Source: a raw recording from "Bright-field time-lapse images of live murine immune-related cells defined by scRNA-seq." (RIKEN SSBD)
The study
The depositors filmed single live mouse cells, then isolated each with an automated cell picker and profiled it by single-cell RNA sequencing, which gave its type. One set covers three cell lines (T cell, leukemia, hematopoietic progenitor), apparently imaged as a mixture (inferred from the file name); another covers primary blood CD4+ T, CD8+ T and B cells.

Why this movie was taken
It is one of many recordings in a collection pairing label-free images with a sequencing-defined cell type; it was not chosen for an event. This cell was typed as the hematopoietic progenitor line. No treatment, stimulus or control is recorded; medium, temperature and substrate are unknown. Single-plane greyscale bright field, 20x objective, inverted microscope; there is no reporter, and brightness is optical contrast that depends on focus. There are 30 frames, 1 min apart, 0 to 29 min. The field is 32 x 32 µm, enlarged 4x to 0.08 µm per pixel (original 0.32 µm), with fixed contrast and no averaging. The crop appears re-centred on the cell in each frame (inferred), so travel across the dish cannot be read.

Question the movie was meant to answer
No specific question is recorded; what do this cell's outline, size and internal texture look like over 29 min, and do they change?

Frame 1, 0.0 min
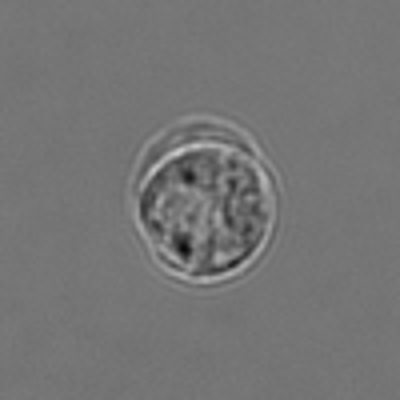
The system is one blood-forming progenitor from a mouse cell line, a cell that grows in suspension and normally stays round because a contractile actomyosin cortex under the plasma membrane balances internal pressure. In such cells the nucleus usually fills much of the interior, leaving a shell of cytoplasm with mitochondria, vesicles and granules. Where the membrane detaches from the cortex, or the cortex weakens, pressure can push out a bleb; actin polymerisation can instead drive a thin lamella. With no stimulus recorded, the movie samples this cell's spontaneous shape changes and organelle movement before sequencing.

The cell now has a nearly round body about 11 µm across, and a broad, smooth cap bulges roughly 2 µm beyond it on one side. The cap is pale and almost free of granules, while a sharp edge continues beneath it, as expected if cytosol has filled a bleb and the organelles remain behind the old cortex. A thin lamella is also possible, and one frame cannot tell whether the cap is growing or retracting. The body is densely textured, with two very dark spots that are probably granules, vesicles or lipid droplets. The nuclear border is not clear. The intact outline and absence of fragments argue against advanced cell death, though they do not prove health.

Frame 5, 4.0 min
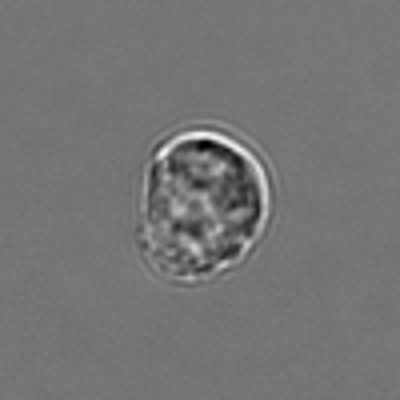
The progenitor is remodelling its edge from minute to minute, which means an active cortex rather than a resting sphere. The pale cap shrinks to about 1.5 µm at 1 min, reaches out to about 3 µm with a lopsided outline at 2 min, spreads along one flank at 3 min and is gone by 4 min. In other cells a single bleb usually swells and retracts within a minute or two, so a cap that re-extends on one side for at least 3 min fits a thin actin-driven lamella or repeated blebbing better than the single bleb I favoured. The granule pattern of the body is still recognisable from 2 to 3 min after a turn of about 12°, so the cap spread then without much rolling of the cell.

The body deforms too: a small knob appears opposite the cap at 3 min, and by 4 min the cell is longer than wide (about 12 by 10 µm), with granular cytoplasm reaching a ragged edge there. Uneven actomyosin contraction probably drives this, perhaps as brief front-rear polarity. The two dark spots can no longer be followed at 4 min, so organelles moved, or the cell rolled or shifted in focus by then, which could also have hidden the cap.

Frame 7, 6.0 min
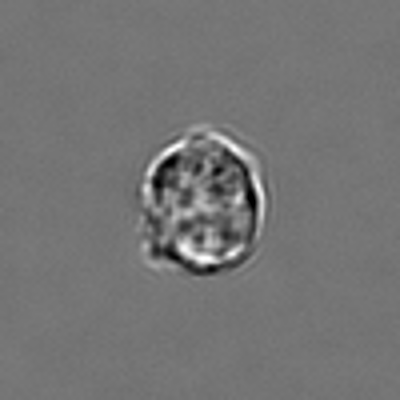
The progenitor again pushes out a thin protrusion at one pole while cytoplasm collects at the other, so the front-rear polarity I suggested now has more support. At 5 min a very faint sheet, about 8 µm wide, reaches roughly 2.5 µm beyond the body opposite the ragged edge, on the same side as the cap seen until 3 min, so this side probably remained the protrusive one. By 6 min only a small bump about 1 µm high remains there. The sheet's low contrast suggests a very thin layer, which favours an actin-driven lamella over a rounded, fluid-filled bleb. Its loss within a minute suggests that it did not adhere firmly, though a tilt out of focus could also hide it.

At the ragged pole, the edge smooths at 5 min, then a dark knob about 2 µm wide juts out beside an indented margin at 6 min. Actomyosin contraction is probably squeezing cytoplasm into it; migrating leukocytes form a comparable rear uropod, but travel cannot be read here. The new bright crescent inside a dark rim near this pole may reflect tilting or a focus shift rather than reorganised organelles.

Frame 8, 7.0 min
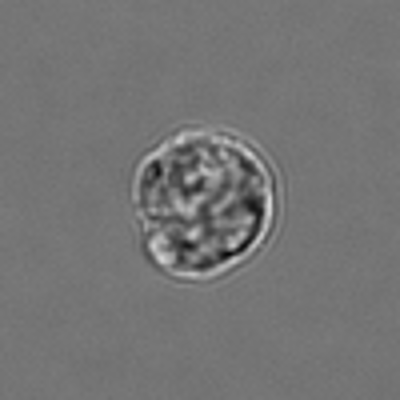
The progenitor has rounded up again, so the front-rear polarity I suggested was at most brief. Within a minute the dark knob and the small bump at the opposite pole are both gone. The body widens from about 9.5 to 11 µm while its length stays near 12 µm, and only a shallow notch remains on the flank beside the former knob. Cortical tension probably relaxed at the pinched margin and evened out around the cell, letting internal pressure push cytoplasm back into a rounder shape. A uropod would be expected to last longer, so the knob was more likely a transient contractile bulge or bleb.

The larger projected area does not show growth, because a cell hardly gains that much volume in a minute; it may have flattened or turned. The bright crescent has disappeared and the rim is now bright nearly all round, which supports a tilt or focus change, so the reshuffled internal texture cannot be read as organelle transport.

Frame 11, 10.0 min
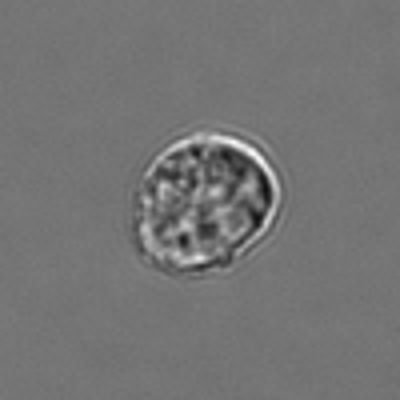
The progenitor keeps its size but not a fixed shape: its cortex pinches, relaxes and becomes uneven again within three minutes. At 8 min it lengthens to nearly 13 µm, with a notch setting off a rounded lobe at one end. By 9 min the notch is gone and the outline is almost round, about 11 to 12 µm across. A local band of actomyosin probably tightened and squeezed cytoplasm into the lobe, then relaxed, letting it flow back.

At 10 min one half of the edge is smooth, while the other is ragged and a knob less than 1 µm high sits where they meet. The ragged half faces roughly the side of the earlier knob and notch, so weak polarity may recur rather than having simply ended; a tilted cell could look similar.

A highly refractile body, probably a vesicle or lipid droplet, keeps nearly the same place at 8 and 9 min. It cannot be identified at 10 min, which a focus change alone could explain.

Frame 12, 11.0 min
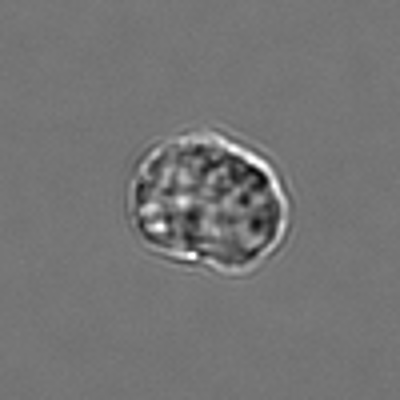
The progenitor's cortex is under uneven tension again, and the whole cell has probably turned as well. Within a minute the ragged half of its margin has become smooth, and a notch now indents one flank. Beside this notch, a rounded lobe about 5 µm wide bulges roughly 1 µm, and the flank across from it has flattened. The cell is hardly more elongated than before (about 12.5 by 10.5 µm, with a length-to-width ratio near 1.2 in both frames), but its long axis has swung by roughly 50–60° clockwise. A turn of that size would carry the small knob of 10 min to the bright point at the edge of the notch, so the two may be the same piece of margin. Local actomyosin contraction probably pinches the margin there and pushes cytoplasm into the lobe, as I suggested at 8 min. The lobe's edge is relatively smooth and poor in granules, so a broad bleb is also possible. The interior has changed too much to confirm the turn.

The loss of the ragged margin weakens my idea of recurring polarity. A rim that is now bright nearly all round suggests that tilt or focus contributed to the raggedness. Two highly refractile bodies, probably vesicles or lipid droplets, appear near one end, but a turn or focus change could have revealed them without any transport.

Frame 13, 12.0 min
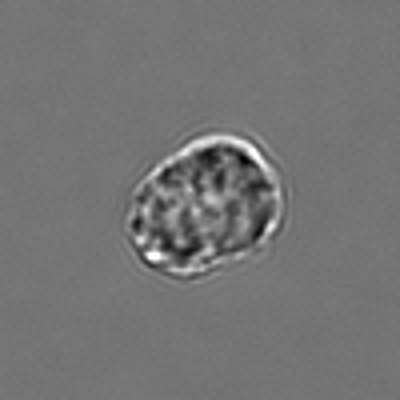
The progenitor's cortex has relaxed at the pinch: within a minute the sharp notch opens into a shallow, slightly concave flank, and the rounded lobe beside it merges into an egg-shaped body. The cell is still about 13 by 10 µm, but it now bulges on the other side of the former notch and its long axis has swung back by nearly 60°, so contraction has probably shifted to another part of the margin and redistributed the cytoplasm rather than ceasing.

Part of this change may be the whole cell turning. Two refractile bodies, probably the vesicles or lipid droplets seen at 11 min, have both moved about 2.4 µm the same way along the margin, keeping a similar spacing. The shallow indentation lies in the direction expected if the cell turned counterclockwise by at least 20°, which explains this paired movement more simply than organelle transport. A 20° turn is much less than the swing of the long axis, and it does not fit the newly flattened opposite flank, so the cell probably turned and deformed together. Some lobes I attributed to contraction may also owe their changing positions to turning.

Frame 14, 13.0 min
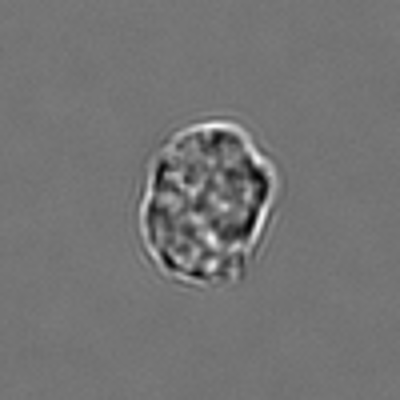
The progenitor has probably turned further the same way, while its cortex pinches in new places. It keeps nearly the same size, about 13 by 10 µm, but its long axis has swung by roughly 35° within a minute. A refractile body near the end of the cell shifts along the margin by somewhat more, about 50°, and the two flattened flanks also lie roughly where such a turn would carry them. This fits the idea of whole-cell turning, either passive in a loosely attached cell or driven by its own shape changes. The body could be a different one, however, because its companion has no clear match and the rest of the interior does not repeat.

Turning alone does not explain the new shallow dents on both flanks, or the ragged knob about 2 µm wide beside a notch at the pole near the refractile bodies. Local actomyosin contraction probably pinches the margin and squeezes granular cytoplasm outward, as in the 6 min knob. The knob lacks the bright rim seen elsewhere, so it may be a bulge or folded membrane lying out of focus.

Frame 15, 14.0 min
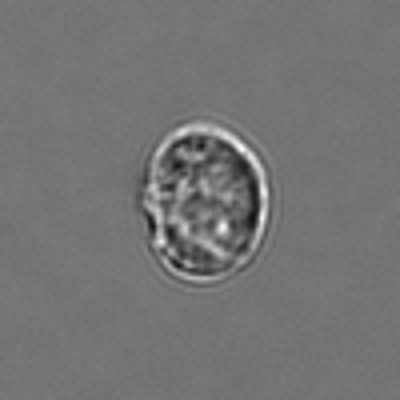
The progenitor's cortex has evened out over most of its margin, while one flank has become pinched or folded. Within a minute the ragged knob and the dents seen at 13 min are gone, leaving a smooth egg-shaped body about 13 by 10 µm. Cortical tension probably became more uniform and drew the knob back in, as at 7 min. The thicker, more continuous bright rim suggests that a focus change also smoothed the outline. The long axis swings by a further 18° in the same counterclockwise sense as in the last two minutes, and the outline fits best after the same turn, so the cell may still be turning slowly.

Along about 5 µm of one flank, the margin is now irregular, and a small dark pocket lies outside a bright inner line. This could be slack membrane folding as the cell evens out, or a small bleb resting against the cortex. The old knob carried round by turning is less likely: that would need roughly a 100° turn the other way. A refractile body also remains in the same end of the cell, though its identity is uncertain. The new 2–3 µm bright streak there could be a surface fold or an organelle or nuclear edge.

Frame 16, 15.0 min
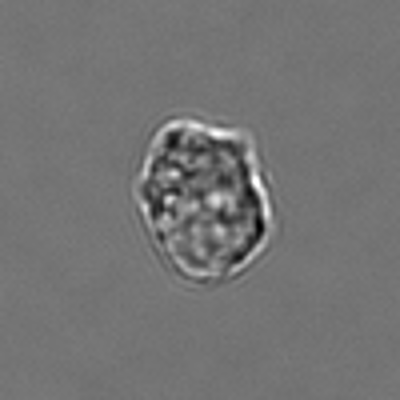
The progenitor's cortex is again under uneven tension, now at several places at once: within a minute the smooth egg shape becomes angular, with blunt corners joined by straight or slightly concave stretches. Internal pressure alone would round the edge, so the shallow dents beside the new corner at one end probably mark local actomyosin contraction, with cytoplasm pushed into the corners between them. Small actin-driven protrusions at the corners are also possible.

The flank that was folded at 14 min is now nearly straight apart from a blunt point less than 1 µm high, and its dark pocket is gone, which fits a brief membrane fold or small bleb. The cell is still nearly 13 µm long and about as wide as before, although rolling about the long axis could also hide the fold. The long axis again swings by nearly 20° counterclockwise, as it did in the previous minute, so slow turning in the plane probably continues beneath these shape changes.

The bright streak has vanished and several refractile bodies are visible, none securely matched to the earlier one, so organelle transport cannot be separated from rolling or a focus change.

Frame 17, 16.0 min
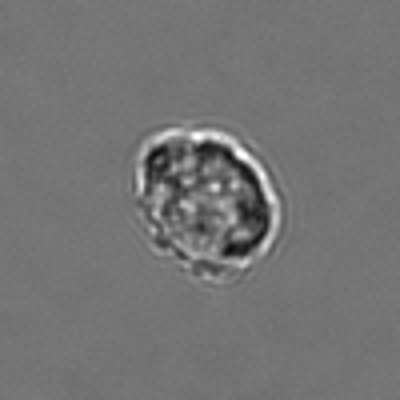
The progenitor's margin has become strongly two-sided: most of the cortex has rounded out under even tension, while one long flank throws out a ragged fringe. The corners and dents of 15 min are gone within a minute, leaving a smooth, oblique egg about 13 by 10.5 µm. Along roughly 10 µm of the opposite margin, a pale, uneven layer with small lobes reaches 1 to 1.5 µm beyond a bright line that continues the body's outline.

That line is probably the old cortex, so the fringe could be several small blebs side by side, or a thin actin-driven ruffle. Its uneven outline and patchy texture differ from the single smooth cap at 0 min. A tilted cell showing an out-of-focus lower edge could also contribute.

The long axis has swung by a further 20°, about 40° since 14 min. Relative to that axis, the fringe lies on the side that was folded at 14 min, so if the cell is turning steadily, the same flank may be repeatedly active, and I was too ready to call the earlier fold brief. The internal bodies have no secure matches.

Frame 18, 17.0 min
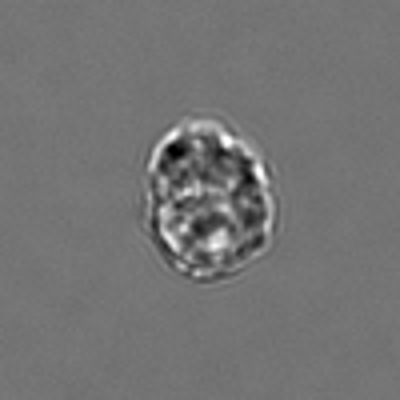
The progenitor has largely drawn in its ragged fringe, leaving a thin, smoother layer against the body. The lobes of 16 min are gone, but along much of the same flank a dark layer about 0.5 to 1 µm wide still lies outside a bright inner line, so the fringe collapsed rather than vanished. Cortex reassembly under small blebs, followed by actomyosin contraction, could pull them back this way; a collapsing ruffle would look similar. The double margin's persistence suggests a longer-lived active or slack patch, as I suspected.

The cell, still about 13 by 10 µm, has probably turned too. Two bright points on the opposite rim shift the same way by roughly 25°, and the layer's ends fit that turn. The long axis may swing somewhat more, so some deformation is likely.

A bright arc now crosses the interior beside a larger bright patch. It could be a nuclear border or a surface fold, but the weaker, broken rim points to changed focus or tilt, so organelle rearrangement is unproven.

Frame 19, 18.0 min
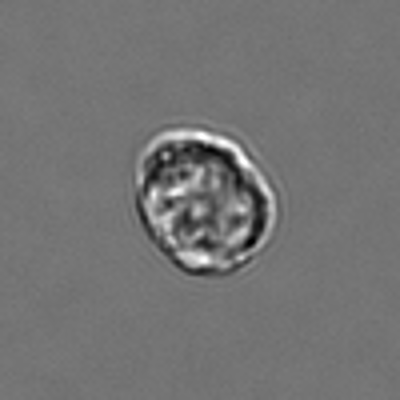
The progenitor's cortex has evened out again, drawing the body into a smoother, slightly less elongated oval, about 12.5 by 10.5 µm against 13 by 10.5 µm. The broken margin is now nearly continuous, with only a shallow dent on one flank, as expected if cortical tension is more uniform. The cell has probably rocked back as well: the long axis swings by roughly 25°, opposite to the turn at 17 min, the two bright points on the rim return to about where they were at 16 min, and the outline fits best after a similar turn. Whole-cell turning therefore explains the swing at least as well as cytoplasm shifting inside the cortex.

The dark outer layer remains about 0.5 µm thick along nearly the same flank, which could mean that the former fringe still holds slack membrane. However, a layer fixed to the cell should have turned with it, and the opposite half has a strong bright rim over a dark band. The brighter side of the rim has faced much the same way through most of the recording while the long axis swung widely, so slanted light or a constant tilt may explain much of this two-sidedness, and I was too confident in calling the layer a longer-lived patch.

A small bright body with a dark ring, probably a vesicle or droplet, lies near the dark spot of 17 min and may be the same one refocused. The bright arc's loss also fits refocusing.

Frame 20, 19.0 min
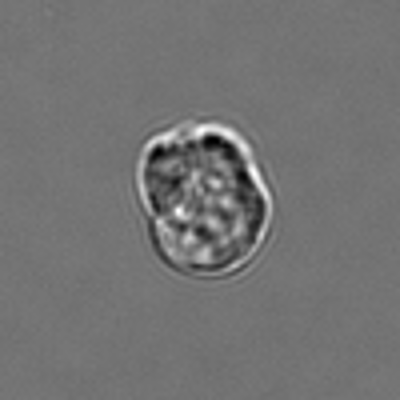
The progenitor's cortex is pinching again at several places, ending the even tension of 18 min. Shallow dents now indent both long flanks, leaving an oblique waist about 9 µm wide in a cell still about 12.5 by 10.5 µm, and the formerly smooth pole has become blunt and uneven. A partial band of actomyosin could tighten both flanks and push cytoplasm toward the ends, but two separate contractions would look much the same. At the blunt pole, a pale bump less than 1 µm high interrupts the rim. It could be a small bleb or a membrane fold.

The long axis swings by no more than about 15°, so reshaping probably contributes more than turning this time. The remaining dark outer layer stays on about the same flank, but this says little about the membrane if slanted light or tilt sets that side. The layer now covers about half its former length and stops at one dent. Slack membrane may have been taken up, although the bright rim's spread also fits changed tilt or focus. The ringed body of 18 min has no secure match.

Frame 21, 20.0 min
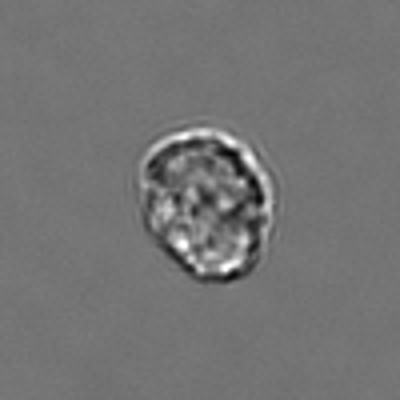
The progenitor's cortex has released the pinches at its waist and blunt pole, and tension now seems to shape the opposite end instead. Within a minute the pale bump and both waist dents are gone, leaving a smooth, broad dome, which fits a small bleb or fold being drawn in. The other end has narrowed to a blunt taper, with one flank straightened over about 5 µm and a small new notch on the other. Local actomyosin contraction there probably pushed cytoplasm toward the dome, since overall size stays near 12.5 by 10 µm.

The dark outer layer now wraps the whole tapered end as far as the notch, so my suggestion that its slack membrane had been taken up looks wrong. Its boundary has retreated toward the dome on both flanks, which favours the cell tipping or a focus change over in-plane turning or a fixed membrane patch. Tipping could also exaggerate the taper. A bright body near the straight flank may be the one seen there before, now about 2.5 µm nearer the tapered end, but the match is insecure.

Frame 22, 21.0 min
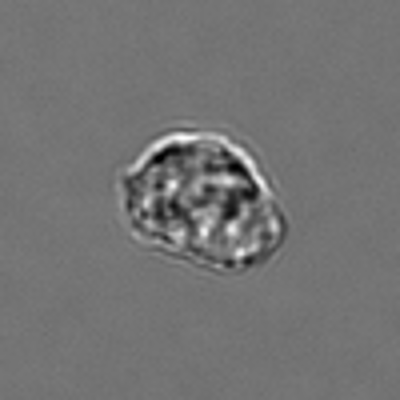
The progenitor has become a lopsided dome: one long flank is still convex, but the opposite one is flat over about 8 µm, and the body is now slightly longer and narrower, about 13.5 by 10 µm. The blunt taper of 20 min has been replaced by a rounded, granular lobe at one end, with a sharp corner at the other. Actomyosin tension along the flattened flank probably pushed cytoplasm toward both ends, and a shallow dent still separates the lobe from the dome, close to the former notch.

Much of the new arrangement may be the whole cell turning. The long axis swings by roughly 43°, and a turn of that size carries the earlier outline closely onto the new one, bringing the taper to the lobe, the straight flank to the flat flank and the notch to the dent. The dome's bright rim still faces the same way, but it has done so through most of the movie and probably reflects slanted light or tilt rather than a fixed part of the cell. The lengthening of the flat flank and the new corner still need deformation. Brief flattening against the dish is possible, but contact cannot be seen.

The thick dark layer around the former taper has thinned to fine double lines, which fits tipping or refocusing better than stable slack membrane. A new 3 µm bright streak beneath the dome has no secure match, so organelle transport remains unproven.

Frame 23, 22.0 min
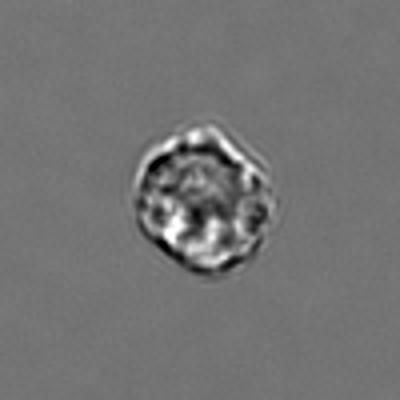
The progenitor has drawn in both ends and become compact again, at about 12 by 11 µm against 13.5 by 9.5–10 µm. Within a minute the rounded lobe and the sharp corner are gone and the flattened flank bows outward. Tension along that flank probably relaxed, letting cytoplasm flow back from the ends. The projected area barely changes, so this looks like redistribution rather than swelling, and a flank resting on the dish now seems less likely.

The former dome has instead become a blunt peak less than 1 µm high, with a straight stretch of about 5 µm on one side. A newly tensed patch of cortex could produce this, as could a small bleb or protrusion at the peak.

A finely textured grey region about 5 µm wide now lies beneath the peak, with brighter, coarser material in the opposite half. It could be part of the nucleus with organelles crowded beside it, but no closed border is visible. The bright streak is gone and the far rim has darkened, so tilt or focus could also explain the new interior.

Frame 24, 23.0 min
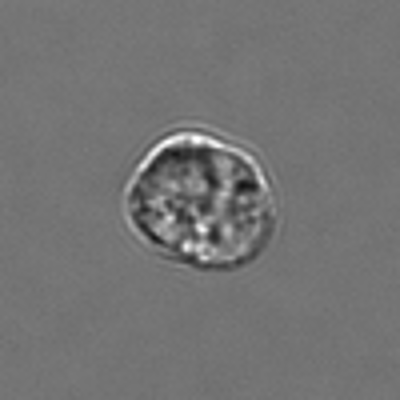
The progenitor's cortex has rounded out its blunt peak, so the patch that seemed tense at 22 min probably relaxed, or a small bleb or protrusion there was drawn in. The peak is now a smooth dome, and the straight stretch beside it has bowed into a convex shoulder, leaving only a shallow dip between them. The cell is still about 12 by 11 µm but now longer across its former short direction, which fits cytoplasm being redistributed without swelling.

Away from the dome, a grey, granule-poor crescent up to about 1 µm thick has appeared outside a pale inner line. It could be a shallow bleb or slack membrane over the old cortex, although a tilted cell would look similar.

The region beneath the former peak remains grey and no more granular than before, apart from a darker band at its edge, while compact refractile bodies, probably vesicles or droplets, cluster near the opposite margin. That persistence is compatible with a nucleus lying to one side of crowded organelles, but there is still no closed border, and the overall contrast has changed, so refocusing may have altered the view without transport.

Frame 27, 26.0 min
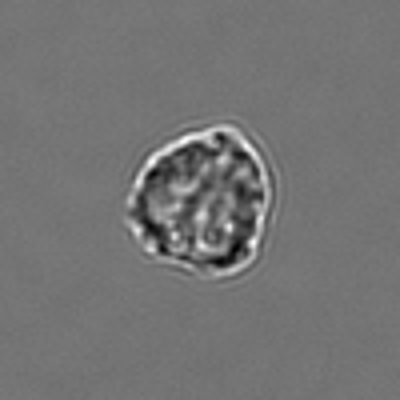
The progenitor's cortex moves from fairly even tension to several local pinches, while the cell stays about 12 by 11 µm. At 24 min the margin is smooth and nearly round except for one low corner. By 25 min that corner is gone, and two notches about 8 µm apart set off a shallow lobe on the same flank, as if actomyosin contracted at both sites and cytoplasm bulged between them. By 26 min both notches have opened, leaving a blunt peak beside a straight stretch, a dent at the opposite end and a beaded patch of margin. Turning probably accounts for part of this last change: the corners of the outline fit best after a turn of about 40°, which brings the lobe's corner close to the new peak. The interior hints at the same turn. The opposite dent and the beading are not explained by it, so tension has probably shifted too.

A dark pocket about 1 µm wide beneath the peak could be folded membrane, a small bleb over old cortex or a vesicle.

The crescent at 23 min is replaced within a minute by a bright rim over a dark band, so tilt or focus now explains it better than slack membrane, though bleb retraction remains possible. A ringed body, probably a vesicle or droplet, keeps nearly its place from 23 to 24 min but has no secure match afterward.

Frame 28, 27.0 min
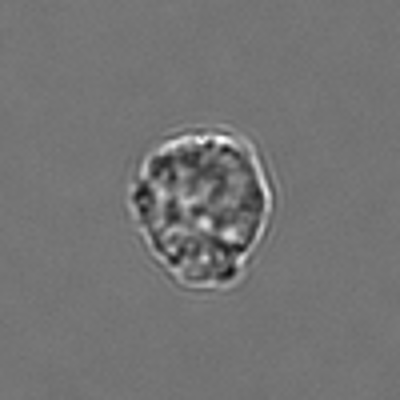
The progenitor has pushed granular cytoplasm into one end while the opposite blunt peak has flattened into a broad cap. Within a minute the dent at that end is replaced by a blunt lobe about 5 µm wide, set off by a notch on one flank and a straightened margin on the other. Actomyosin contraction on both sides probably squeezed cytoplasm outward, since the cell remains about 12 by 11 µm. The lobe is packed with granules, so a fresh, organelle-poor bleb is less likely.

Two refractile bodies, probably vesicles or droplets, seem to persist from 26 min about 2.3 µm apart, in the same orientation and shifted by less than 1 µm. If the match holds, local deformation explains the lobe better than whole-cell turning. Their softer outlines suggest changed focus.

The beaded patch has become a low bump over a dark, ringed pocket, possibly a small bleb or a vesicle at the cortex. The pocket beneath the former peak has mostly gone, which weakens a stable vesicle there.

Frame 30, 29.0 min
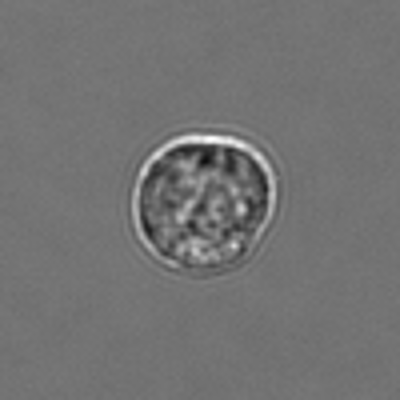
The progenitor ends the movie nearly round, as its cortex releases the pinches of 27 min and draws granular cytoplasm back from the lobe. Most of this happens by 28 min: the lobe, its notch and the opposite flank's low bump are gone, leaving a smooth margin with a straight stretch and one shallow dent. The body also turns by about 15°: its granule pattern is still recognisable after that turn, and the two refractile bodies of 27 min lie within about 0.5 µm of where it would carry them. The organelles thus kept much of their arrangement while the margin was remodelled. By 29 min the outline is nearly round, about 11.5 by 11 µm across the rim, with only a flattened patch near the former lobe. More even actomyosin tension probably drives this; the slightly smaller outline could mean a taller cell rather than lost volume.

So small a turn in the plane would not hide the lobe or the bump, which makes their loss by 28 min more likely real retraction, and the bump a bleb rather than a stable cortical vesicle. By 29 min the pattern can no longer be followed. The rim stays faint for about 4 µm where the lobe was, beside a cluster of refractile bodies, but tilt could explain this.

Over 29 min, the cell keeps roughly its size and repeatedly deforms and recovers, without division, lasting polarity or visible breakdown.

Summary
This progenitor behaves as a pressurised, loosely held cell whose shape depends on its cortex. Actomyosin probably tightens in patches, pinches the margin and pushes cytoplasm elsewhere, then relaxes so the cell rounds up again. At 0 min the body is nearly round, about 11 µm across, under a pale, granule-poor cap that changes shape until 3 min and is gone by 4 min. A very faint sheet at 5 min on the cap's side and a granular knob at 6 min at the opposite pole suggest brief polarity, but both are gone by 7 min. Pinches and lobes then come and go within a minute or two, as with the notch and lobe at 11 min. A lobed fringe appears along one flank at 16 min and is mostly drawn in by 17 min. The cell stretches most at 21 min, to about 13.5 µm, is compact at 22 min, and extends a granular lobe at 27 min. By 29 min it is nearly round, about 11.5 by 11 µm. Whole-cell turning probably contributed repeatedly: the long axis swings steadily by about 95° from 12 to 16 min, and the outline at 21 min fits that at 20 min turned by about 43°. The clearest case is 27–28 min, when the granule pattern survives a turn of about 15°.

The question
The movie answers this partly. The outline clearly changes: it is nearly round with a cap at 0 min, notched at 11 min, fringed at 16 min, a lopsided dome at 21 min and nearly round again at 29 min. Body size changes little, with most axes between 10 and 13.5 µm and no sustained growth or shrinkage, but one plane shows projected size, not volume. The interior stays coarsely granular, with dark spots and refractile bodies. Its pattern usually cannot be followed from one minute to the next, with exceptions such as 2–3 and 27–28 min. Tilt, rolling and focus could produce much of that, so organelle movement is not shown. One side of the rim is brighter in the same direction through nearly the whole movie, however the cell turns, so slanted light or tilt, rather than the cell's own polarity, probably sets this two-sidedness. The nuclear border is never clear, and travel cannot be read. In other animal cells, cortical contractions can cycle every 60–200 s (PMC8982894), so one frame a minute may miss whole steps. One untreated cell cannot show what is typical: another cell of this line, filmed the same way, stayed closer to round, and a second repeatedly put out lobes.

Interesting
1. The cell makes at least two kinds of protrusion: the smooth, granule-poor cap at 0 min and the granule-packed lobe at 27 min. The first could be a bleb or lamella, the second contractile squeezing. I am fairly sure they differ, but unsure of the mechanisms. Imaging labelled actin, myosin II and membrane, with and without blebbistatin or an Arp2/3 inhibitor, would separate them.

2. One flank looks folded at 14 min, fringed at 16 min and double-edged at 17 min, and from 14 to 16 min it keeps the same side of the cell while the long axis turns. It could hold slack membrane or weakly attached cortex. Confidence is low, because the later dark layer keeps to one side of the view rather than turning with the cell. Rapid z-stacks with membrane and phospho-ezrin/radixin/moesin labels (the latter in fixed cells) could test this.

3. Deformations repeatedly recover within minutes without lasting polarity. The cell may be spontaneously active but lack adhesion or a guiding cue. I am confident about the recovery, but the cause is a guess. Filming many cells on fibronectin or in a CXCL12 gradient, with a fixed field of view and several frames a minute, would show whether polarity and travel become stable, and whether contractions travel round the cortex.

